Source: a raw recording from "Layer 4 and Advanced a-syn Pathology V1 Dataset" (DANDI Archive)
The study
Alpha-synuclein preformed fibrils, which seed Lewy-like aggregates, were injected into mouse primary visual cortex (V1), and neuronal calcium was later imaged there in living mice: layer 4 at 3-6 months, and a different mouse line at an advanced stage.

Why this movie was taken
It is one of many runs collected to follow activity over months; nobody chose it for what it shows. Scnn1a-Cre:GCaMP8s mouse 1095, 3 months after injection; the file does not say whether it got fibrils or was a control. Two-photon imaging of GCaMP8s, mainly in layer 4 excitatory neurons; it brightens when they fire and does not label aggregates. Left: fluorescence, fixed contrast. Right: same field, dF/F against each pixel's 30th percentile in this clip, 0% (black) to +64% (white); fine speckle is noise, embossed edges are tissue motion. The run is labelled DG, read as drifting gratings; stimulus times are not stored. Clip 0-59.6 s, 150 frames, each averaging 4 raw frames (10 Hz), so fast events are blurred; excerpt of raw frames 25-624 of 1500. Rigidly aligned, smoothed; no bleaching correction stated. Scale not recorded; the view may be rotated or mirrored.

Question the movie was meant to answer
How does calcium in these V1 neurons behave over time during a visual stimulation run?

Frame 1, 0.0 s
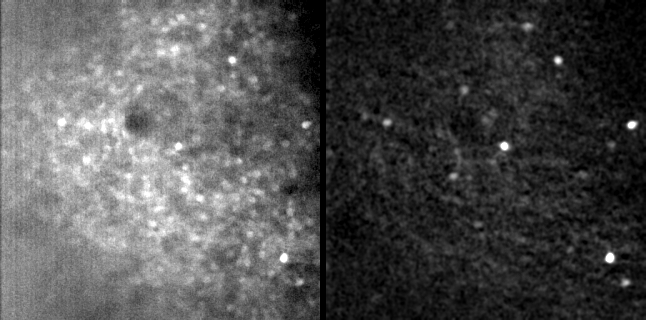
Layer 4 excitatory neurons of primary visual cortex, small and densely packed, fill much of this plane. They are the main cortical targets of visual thalamus: thalamic axons release glutamate onto them, as do neighbouring cells, while local interneurons hold their firing in check. When a cell spikes, voltage-gated channels admit calcium, which GCaMP8s binds and brightens; pumps and exchangers then clear it. In other mouse V1 recordings, each cell responds best to certain grating orientations and directions, so a run like this should recruit different small groups in turn. The study asks whether alpha-synuclein seeding alters that activity, but aggregates are invisible here and this mouse's treatment is unknown.

At this moment firing is sparse. A handful of scattered somata stand well above their own baselines, the strongest at or above the +64% limit, and several others are weakly raised, while most labelled neurons sit near rest. Bright fluorescence alone does not mean activity, since many bright cells vanish in dF/F. In the close-up, faint thin processes near two active somata are probably dendrites carrying calcium too. The dark round gap among the cells is probably a blood vessel, which holds no indicator. Whether a grating is driving these cells cannot be told from one frame.

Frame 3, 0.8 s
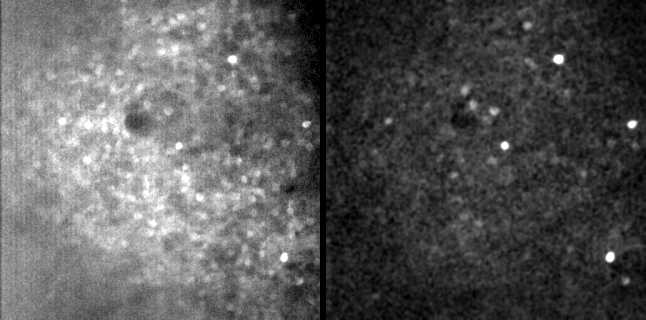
Activity is shifting between cells while overall firing stays sparse. The neuron in the upper part of the field, already active, changes little at first, then brightens to the display limit within the last 0.4 s, probably because a fresh burst of spikes let in calcium faster than it was cleared. Two somata beside the presumed vessel also rise and now stand out in raw fluorescence. Meanwhile, a soma on the far side of the vessel and another below it fade, as expected when firing slows and pumps and exchangers remove calcium. Three other strong cells stay at the limit, which hides any change in their firing.

The tissue between somata is slightly brighter while the vessel stays dark, possibly from calcium in many fine dendrites and axons, though a small focus shift could contribute. Shared visual drive could explain the new risers, but so could spontaneous activity. The processes I called dendrites have mostly vanished although one nearby soma remains bright, so they may have been motion edges.

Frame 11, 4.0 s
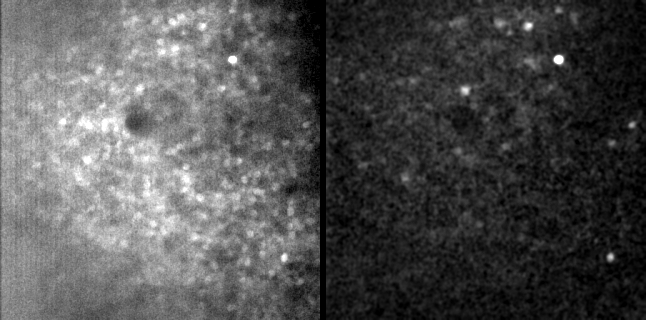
Several strongly active neurons are now winding down while a smaller set takes over. The soma below the vessel stays at the display limit until about 1.2 s, then fades almost to its surroundings by 4.0 s; the two near the far edge and lower corner decline more slowly and remain raised. Calcium extrusion is evidently outpacing entry. In other work GCaMP8s decays within a fraction of a second after a few spikes, so these seconds-long declines probably reflect tapering firing or a large calcium load.

The two somata beside the vessel peak one after the other and are weak by 2.4 s. A cell near the far edge rises by 2.8 s, then partly fades, while one just above the vessel and another near the top brighten by 3.6 s. The upper neuron never leaves the limit, suggesting sustained firing or persistently high calcium. The staggered turnover could reflect changing gratings, but spontaneous activity fits too. The diffuse brightening between somata has also subsided.

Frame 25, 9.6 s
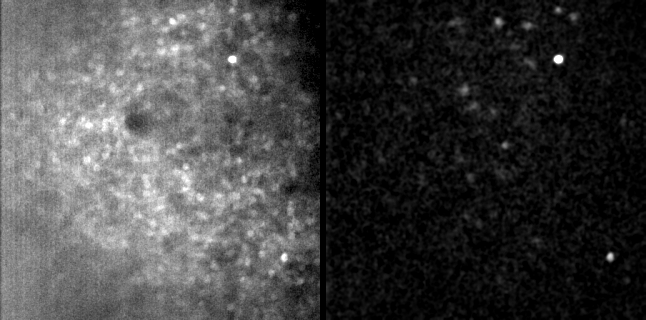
A small group of neurons near the top of the field is recruited in turn, then quiets, while others fire again. One is already strong and stays near the limit to about 8.4 s; the cell at the field's edge joins it by 5.6 s, a weaker neighbour follows at 6.0 s, and another jumps from weak to strong between 6.0 and 6.8 s. All four weaken together from about 8.8 s and are clearly lower by 9.6 s. Nearby cells may share thalamic or local input, but without stimulus times this could equally be spontaneous.

The lower-corner soma fades until about 6.8 s, then recovers by 8.8 s, so its earlier decline was a pause, with renewed spiking probably reloading calcium. The cell above the vessel likewise dips and briefly rebounds at about 8.4 s, and two cells near the vessel rise in succession.

The tissue between somata, modestly raised at 6.8–7.6 s, drops by 9.6 s, perhaps as fine processes quiet. Tissue motion around 8.4-8.8 s means a focus shift may exaggerate this late fading. The upper neuron remains at the limit throughout.

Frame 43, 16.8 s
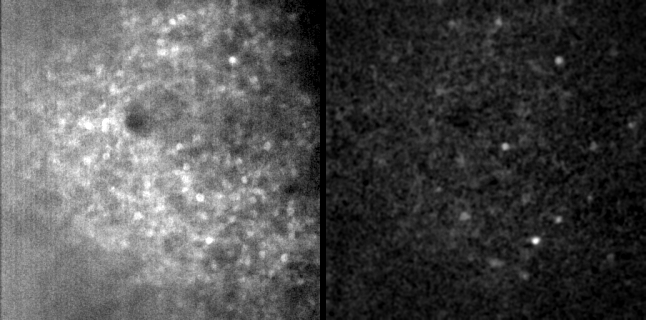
The most persistently active neuron is losing its calcium load in steps while activity shifts toward the middle and lower field. The upper neuron's saturated core shrinks from 9.6 s, partly recovers at 12.0 and 14.0 s, and by 16.8 s the cell is clearly below the display limit. That is far slower than GCaMP8s decay after a few spikes (half-decay about 200 ms in mouse brain, PMC10060165), and the recoveries suggest that short bursts interrupted a tapering discharge. The fall also argues against a damaged cell permanently loaded with calcium.

The lower-corner soma's rebound collapses by 10.8 s and is gone by 12.0 s. One of the top cells fires again, brightening sharply at 13.2-14.0 s. The central soma nearly quiets at 13.2 s, fires again to peak at 15.2 s, then weakens, while a lower soma flickers before climbing to its strongest at 16.8 s. A far-edge cell shows one brief transient at 14.4 s. Repeated responses could follow recurring grating orientations, but spontaneous bursts fit too.

The tissue between somata rises at 12.0 s, dips, then rises again. Fine processes may be active together, but the weak fluorescence over the vessel also swings at 12.0 s, so a focus shift or changing out-of-focus light remains possible.

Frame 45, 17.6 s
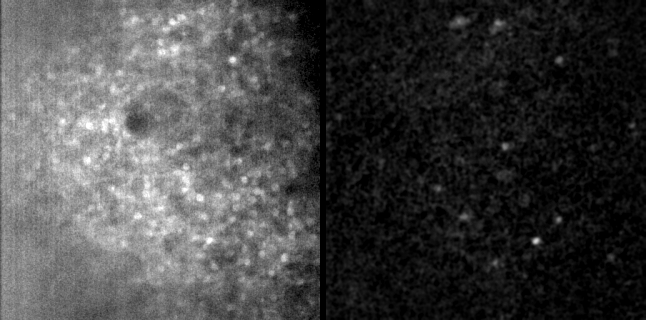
A brief, weak wave of firing passes through several neurons and is already subsiding. At 17.2 s a loose cluster of dim somata in the middle and lower field rises together, along with a cell near the lower corner. By 17.6 s nearly all have weakened, some back to their earlier level and others only partly, a rise and fall quick enough for GCaMP8s reporting only a few spikes each. Their near-simultaneous onset suggests shared thalamic or local excitation, cut short perhaps by inhibition, though the frames cannot show that.

Two sites near the top also brighten by 17.2 s but stay raised, so part of that region is active again. The central soma strengthens slightly, then weakens by 17.6 s, and the upper neuron keeps losing calcium. The lower soma dims only slightly, so it probably keeps firing.

The tissue between somata darkens by 17.6 s, as expected if many fine processes quiet together, although a small focus shift could also contribute.

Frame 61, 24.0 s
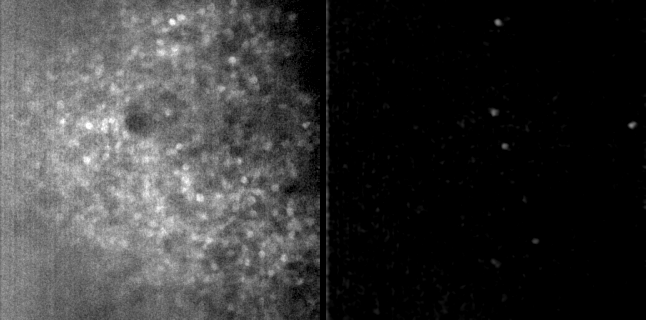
Two bouts of firing rise and fall here, separated by a lull. By 18.8 s several dim central and lower somata and the tissue between cells have brightened. At 19.6-20.0 s the central and lower somata are strongest, with a lower-corner cell active, and most weaken by 20.8 s. The central soma is nearly quiet at 22.0 s, then brightens sharply to peak at 23.2 s, when a cell beside the vessel fires its strongest burst so far. The central soma's peaks near 15.2, 19.6 and 23.2 s come about 4 s apart. That spacing would suit recurring visual drive, but three peaks without stimulus times cannot exclude spontaneous bursts.

Firing is not uniformly shared: one top cell and the far-edge cell strengthen during the lull and stay active, while the lower soma gradually loses calcium. The upper neuron rebounds weakly at 20.0-20.4 s, then is close to baseline by 22.0 s, supporting a reversible load.

At 24.0 s only a handful of somata stand out. Inhibition or lost drive may have quieted fine processes, but such field-wide darkening, with a displaced image edge, probably includes a focus shift.

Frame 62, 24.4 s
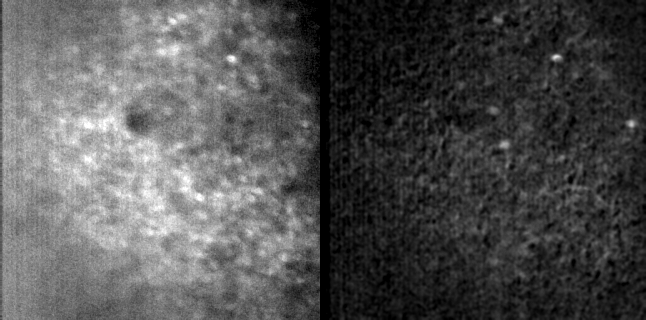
One upper-field soma, apparently the upper neuron that had returned to baseline by 22.0 s, probably fires again. It goes from no visible dF/F signal to one of the strongest in the field, although neighbouring somata blur and lose contrast. A fresh burst of spikes letting in calcium is the likeliest cause, but a focus shift could add to it.

Most of the field cannot be read so directly, because the tissue moved: small somata smear together and embossed edges cover the dF/F view. The broad brightening between cells reverses the darkening at 24.0 s, which strengthens the view that focus contributed to that drop. Some may still be activity in fine processes, since the vessel stays dark. Movement by the mouse could cause such a shift, and in other work running and arousal raise V1 activity, but behaviour is not shown.

The far-edge and central somata stay raised, so their calcium persists through the disturbance. The top cell's fading and the loss of two weak lower cells may be blur rather than silence.

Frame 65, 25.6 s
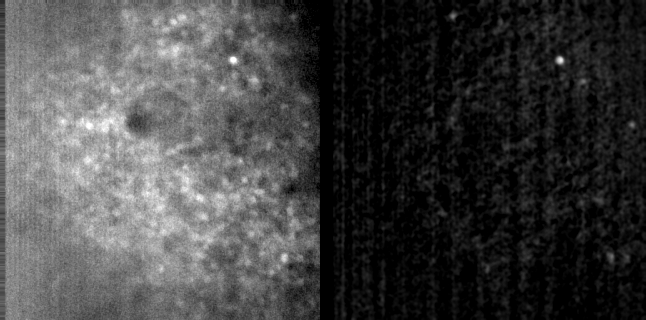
The upper neuron is firing again while most other active cells quiet. Its signal strengthens to the display limit by 24.8-25.2 s and stays strong at 25.6 s. The tissue sharpens briefly at 24.8 s but blurs again by 25.6 s, yet the cell remains bright through both states while other somata do not brighten with it. A focus artefact at 24.4 s is therefore unlikely, and renewed calcium entry more convincing. The cell loaded, cleared and reloaded within this clip, so its calcium handling is dynamic.

The central soma fades by 25.2 s and cannot be made out by 25.6 s, as with a close neighbour seen at 24.8 s; the blur may hide what remains of them. A soma nearer the lower corner also shows only a brief rise. The far-edge cell dims more gradually, while the lower-corner cell and one beside it are weakly raised by 25.2-25.6 s.

The tissue between somata darkens most by 25.6 s. Fine processes may be quieting after a shared bout, but the image edge is displaced again, so a focus shift could deepen this drop and hide weak cells.

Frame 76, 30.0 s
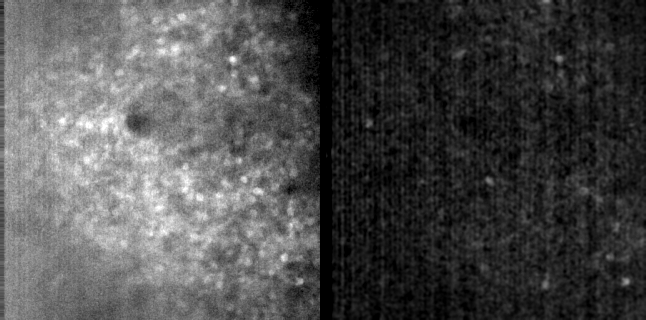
Firing now passes between a few neurons in relay while most of the population stays quiet. The upper neuron stays at the display limit to about 28.0 s, falls below it by 28.8 s and is weak by 29.6 s. From below the limit to a weak signal takes little more than a second, much as in the last steep part of its earlier decline. The cell can therefore clear calcium quickly, which strengthens the view that continued firing, not slow clearance, prolonged the first load.

The lower-corner cell peaks near 26.4 s and fades as a neighbour closer to the corner climbs to its peak at 28.4 s. Two touching bright spots above the vessel, probably adjacent somata or one soma with a proximal dendrite, surge between 27.2 and 28.4 s, are about half gone by 29.2 s and mostly spent by 30.0 s. Shared input could explain this overlap, but the sequence does not show that one cell drives another.

By 30.0 s only scattered weak somata remain, apart from the soma nearest the corner. The tissue between cells brightens slightly, but renewed displacement and striping make that hard to read as activity.

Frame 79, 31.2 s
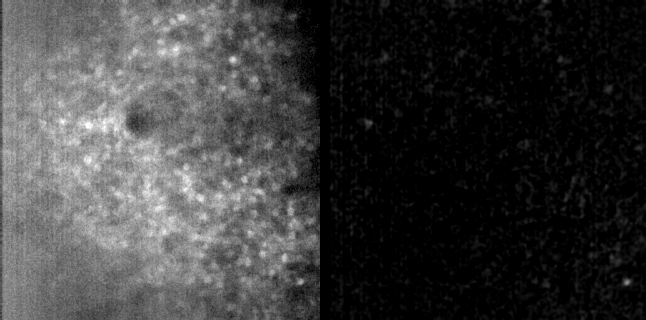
The population settles into its quietest state so far, with firing in most neurons too sparse to show. A soma in the lower middle of the field, not the central one active earlier, ends a brief transient: weak at 30.0 s, it is largely lost by 30.4 s. The upper neuron dwindles to almost nothing by 31.2 s, so its second calcium load has nearly cleared too. A weak cell along the lower side fades only at the end.

One neuron outlasts them: the soma nearest the lower corner, probably the one that peaked at 28.4 s, brightens slightly at 30.4 s and still stands out at 31.2 s. Continued spiking probably replaces the calcium it removes. A cell well beyond the vessel, farther out than the one active at 0 s, also stays faintly raised.

The tissue between somata stays modestly bright to 30.8 s, then drops across nearly the whole field within 0.4 s. Fine processes could fall silent together, through lost drive or inhibition, but so uniform a drop, with outlined edges, probably includes a focus shift that also hides weak cells.

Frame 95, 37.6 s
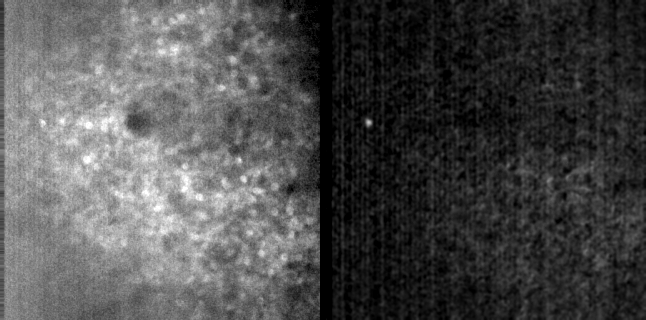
The layer 4 population sinks into a deeper, longer lull, broken only by brief firing in a few neurons. The lower-corner soma that outlasted the others clears its calcium by 32.4 s, so its spiking probably stopped. The cell on the far side of the vessel strengthens by then, as does one at the opposite edge of the field. Both weaken by 33.2 s, and by 35.6 s almost nothing rises above baseline.

Resting somata stay sharp and in place through this trough, so lost focus alone is unlikely to explain it. Weak thalamic drive, as during a blank screen, or stronger inhibition could keep cells below threshold, but stimulus timing is unknown and dF/F cannot show signals below baseline.

The opposite-edge cell flickers faintly at 36.4 s. By 37.6 s the cell beyond the vessel is bright again, probably from a new burst: its compact signal far exceeds its surroundings. The accompanying field-wide brightening, with striping and embossed edges, is probably mostly tissue motion rather than shared firing.

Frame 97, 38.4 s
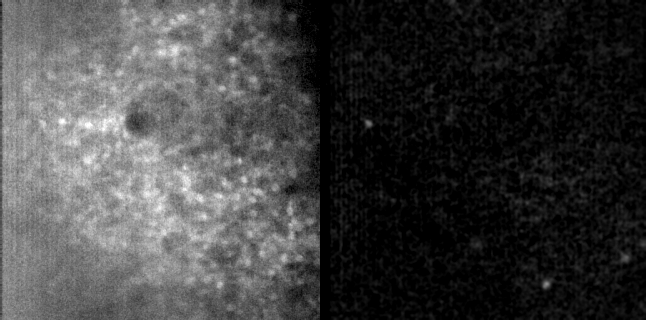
The lull begins to lift as firing restarts in a few neurons rather than across the population. Two somata in the lower field, indistinct at 37.6 s, appear by 38.0 s and stand out at 38.4 s, the one nearer the lower edge more strongly. They brighten while the tissue around them darkens, so fresh spiking and calcium entry explain them better than motion. Their close timing could reflect a shared drive, such as a new grating, but two spontaneous bursts would look the same. A third, fainter soma in the lower middle may be joining them.

Meanwhile, the cell beyond the vessel dims but stays above baseline, probably because its burst is tapering and extrusion now exceeds entry.

The field-wide brightening collapses as the striping and displaced image edge recede, with most somata still at rest. This supports the earlier reading that it was mostly motion, although a small contribution from fine processes cannot be excluded.

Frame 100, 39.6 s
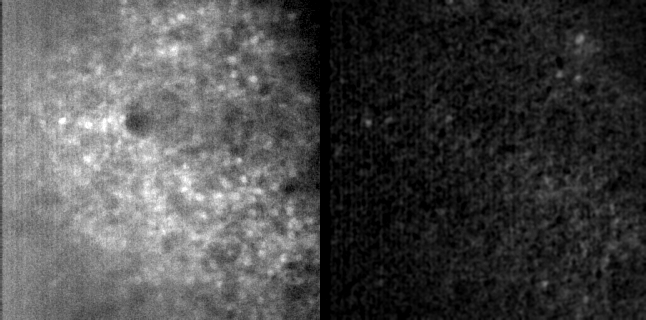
Firing restarts in new places as the two lower-field neurons wind down. The soma near the lower edge weakens from 38.8 s and is faint by 39.6 s, while its partner lasts until 38.8 s and then sinks towards its surroundings. One soma below the vessel and one beside it brighten in turn, peaking around 39.2 s. The first is lost and the second weak by 39.6 s, a time course that fits a few spikes followed by quick calcium clearance.

Two neighbouring somata in the upper field rise together from 38.8 s and stand out at 39.2 s, before the background changes, so real calcium entry is likely. Shared input could recruit such a pair, but coincident spontaneous firing is possible. A hazy patch above them, perhaps fine processes or an out-of-focus cell, precedes a brighter soma there at 39.6 s. That last rise is less certain, because striping and dark edges beside the pair signal tissue motion, which probably also explains the field-wide brightening.

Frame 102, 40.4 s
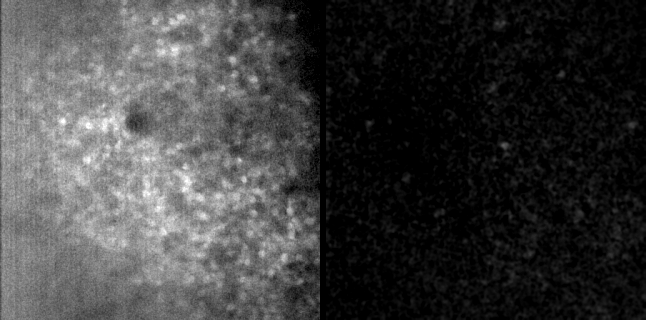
The upper-field group falls quiet almost together, and firing passes to a single central neuron. The pair and the soma above them are still clear at 40.0 s, although the striping and field-wide brightening have eased. This makes the upper soma's rise, which I had called less certain, more likely to be real calcium entry. By 40.4 s that soma and one of the pair are lost and the other is weak. Spiking probably stopped in all three, perhaps as shared drive ended, leaving extrusion to clear a modest load within 0.4 s, which is plausible for GCaMP8s after a few spikes.

The cell beyond the vessel also fades by 40.4 s. Meanwhile, a compact soma in the middle of the field appears, probably from a fresh burst, since it brightens while its surroundings darken.

The tissue between somata returns to low signal, as expected if motion caused much of its brightening. A focus shift could still exaggerate the upper group's abrupt loss.

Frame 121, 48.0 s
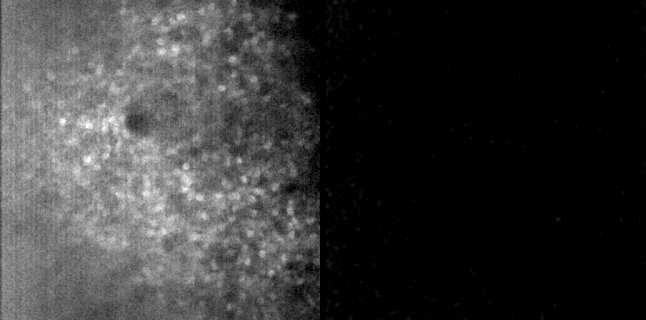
The population sinks into its deepest lull, after two brief bouts led by different neurons. The cell beyond the vessel, nearly quiet at 40.4 s, is bright in both views from 41.6 to 42.8 s. A soma cut by the top edge of the field fires over the same interval and peaks at 42.4 s, brighter than any other cell then. Both are almost gone by 44.0 s. At 44.8 s a neighbour of the cell beyond the vessel, lying nearer the vessel, fires first, together with the upper pair; the outer cell follows and is the stronger by 45.6 s. Renewed bursts separated by calcium clearance fit this well, since these compact signals far exceed their surroundings.

The central soma has faded by 41.6 s. Several weak sites in the lower field and the tissue around them rise then, perhaps through shared input, though motion could contribute. A lower-corner soma fires briefly at 45.6 s.

By 48.0 s almost nothing exceeds baseline, while resting somata stay sharp. Weak visual drive or strong inhibition could silence most cells, but even the background speckle disappears, so bleaching or slow focus drift may be lowering the whole field and hiding small responses.

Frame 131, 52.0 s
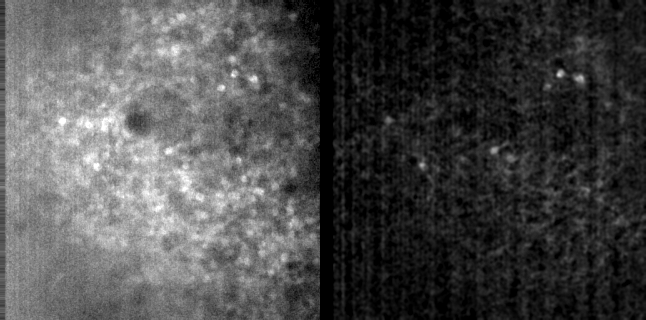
The long lull ends in two steps: one or two neurons fire first, then several scattered cells. The leading soma lies beyond the vessel but is the inner neighbour of the cell that led the bouts after 31 s; that outer cell stays silent. This inner soma, probably the one already active at 0 s, gives only weak flickers until 50.0 s. It brightens sharply by 50.8 s, together with a weaker soma below it, and both dim by 51.2 s. Their compact signals against a nearly black field point to real bursts followed by calcium clearance.

By 52.0 s the first has weakened further, while the second is brighter again, so it has probably fired anew. The upper-field pair and a soma in the middle of the field join in. One of the upper pair and the middle cell now stand out in raw fluorescence where little showed before, which favours calcium entry. A new grating or a change in arousal could recruit these separate groups together, but neither is recorded.

The simultaneous field-wide brightening, with striping and a displaced image edge, is probably mostly motion. Its return shows that irreversible bleaching alone cannot explain the earlier darkness; focus or reduced activity probably contributed.

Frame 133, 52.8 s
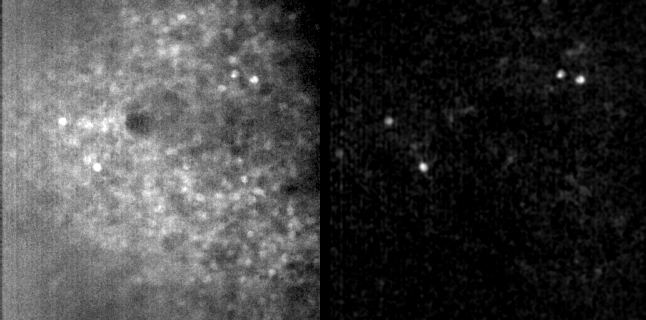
Firing concentrates in two small groups of neurons while the central cells drop out. The soma below the inner cell beyond the vessel climbs steeply by 52.4 s and by 52.8 s is among the two strongest signals in the field, bright in raw fluorescence too, so repeated spiking is probably loading calcium faster than it is cleared. The inner cell itself stops fading and strengthens slightly.

The upper pair moves nearly in step: both members hold at 52.4 s and then surge together by 52.8 s, one of them standing out more against its surroundings. Shared thalamic or local input would explain this, although two cells with similar tuning would look the same.

The soma in the middle of the field is faint by 52.4 s and gone by 52.8 s. Its neighbour outlasts it briefly, as expected when a few spikes are followed by rapid calcium clearance. The background falls as striping eases, supporting motion as the main cause of the earlier field-wide brightening. The four remaining somata stand out against that decline, making genuine calcium entry convincing.

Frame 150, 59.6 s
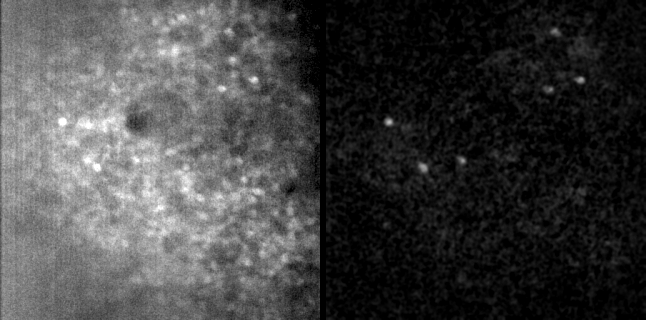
Activity keeps returning to a few neurons while new partners join briefly. The soma below the inner cell beyond the vessel stays strong to about 54.0 s, then falls to a faint signal by 57.2 s, as expected if its spiking tapered, and rises again at 59.6 s. The inner cell, weak at 54.0 s, becomes the brightest by 57.2 s, so these neighbours are not locked together. The upper pair fades together from 53.2 s, but one member has lost most of its signal by 54.0 s while the other stays raised and peaks again at 55.2 s, so they share one burst and then part, as differences in tuning or input strength would allow. The upper neuron, silent since about 31 s, flashes at 53.6 s and is gone by 54.0 s.

A spot on the vessel's upper rim brightens at 53.2 s, and a soma beside the vessel peaks at 55.2 s, then both fade by 57.2 s. A lower-field soma fires near 54.4 s. A third upper neighbour appears at 57.2 s, dips, and returns at 59.6 s as a soma below the vessel and one near the top join in. Shared drive could explain this last recruitment, but so could spontaneous bursts. The whole field dims at 56.0 and 58.4 s and brightens at 59.6 s, so focus or motion may exaggerate these shared swings.

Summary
Layer 4 excitatory neurons sum thalamic and local glutamate input, while interneurons limit their firing. Spikes admit calcium, GCaMP8s brightens, and pumps and exchangers clear the load. Throughout, a few scattered somata were active while most stayed near baseline. At 0 s several were at or near the display limit, and over the next seconds most wound down as others took over. The upper neuron stayed fully loaded to about 9.2 s, declined in steps to near baseline by 22.0 s, reloaded at 24.4-28.0 s, cleared by about 31.2 s and flashed once more at 53.6 s. Multi-cell bouts came at 17.2, 19.6 and 23.2 s. Activity then sank into lulls, deepest near 35.6 and 48.0 s, broken by short bursts, several led by an outer cell beyond the vessel. From 50.8 s firing returned in that cell's inner neighbour, the soma below it and an upper pair; six somata stand out at 59.6 s. Sites standing out by at least 15% from their local surroundings fell from about nine per frame in the first 10 s to about two at 30-50 s, then rose to about four. Field-wide brightening at 24.4, 37.6 and 52.0 s was probably mostly tissue motion.

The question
The movie answers this partly. It shows sparse, largely asynchronous calcium transients: active cells turn over, some lasting under a second and others many seconds, and several fire again. The 0.0, 17.6, 40.4 and 59.6 s frames show different active sets against a largely resting population, with some sites recurring; 30.0 s shows few active cells, though striping limits that reading. Whether gratings drove any of this cannot be decided, because stimulus times are not stored; the central soma's bursts about 4 s apart at 15.2-23.2 s are suggestive but few. The whole field dimmed by about a tenth over the clip. Another run from this mouse and a spontaneous run from another mouse did not dim, so bleaching is not inevitable, and focus drift or reduced activity may contribute. Motion, focus shifts and possible bleaching limit claims about the population level. Nothing here bears on alpha-synuclein: treatment is unknown, aggregates are unlabelled, and there is no known control to compare.

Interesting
1. The upper neuron's first load took about 12 s to clear and its second about 4 s, yet the last steep fall took about 1.2 s both times, and the first decline was interrupted by rebounds. Continued, tapering firing therefore explains the long first load better than slow clearance. Fairly confident. Faster imaging with simultaneous cell-attached recording would separate spiking from extrusion.

2. Neighbouring somata differed in how closely they shared firing. The upper pair rose and fell nearly together (38.8-40.4 s, 52.0-54.0 s) before one fired alone near 55.2 s, whereas the inner cell beyond the vessel and the one below it took turns. They may share some input but differ in tuning. Confident of the pattern, unsure of the cause. Stimulus-aligned tuning and noise correlations against distance, with neuropil subtraction, would test it.

3. New soma signals appeared about twice as often per frame in the quarter of frames most distorted by motion or focus change, including 24.4 and 52.0 s. A spontaneous run from another mouse shows the same link, so gratings are not required for it. Arousal or running may recruit cells; motion or focus change could create part of this. Low confidence in the cause. Recording running and pupil size, with a calcium-insensitive reference fluorophore, would distinguish them.

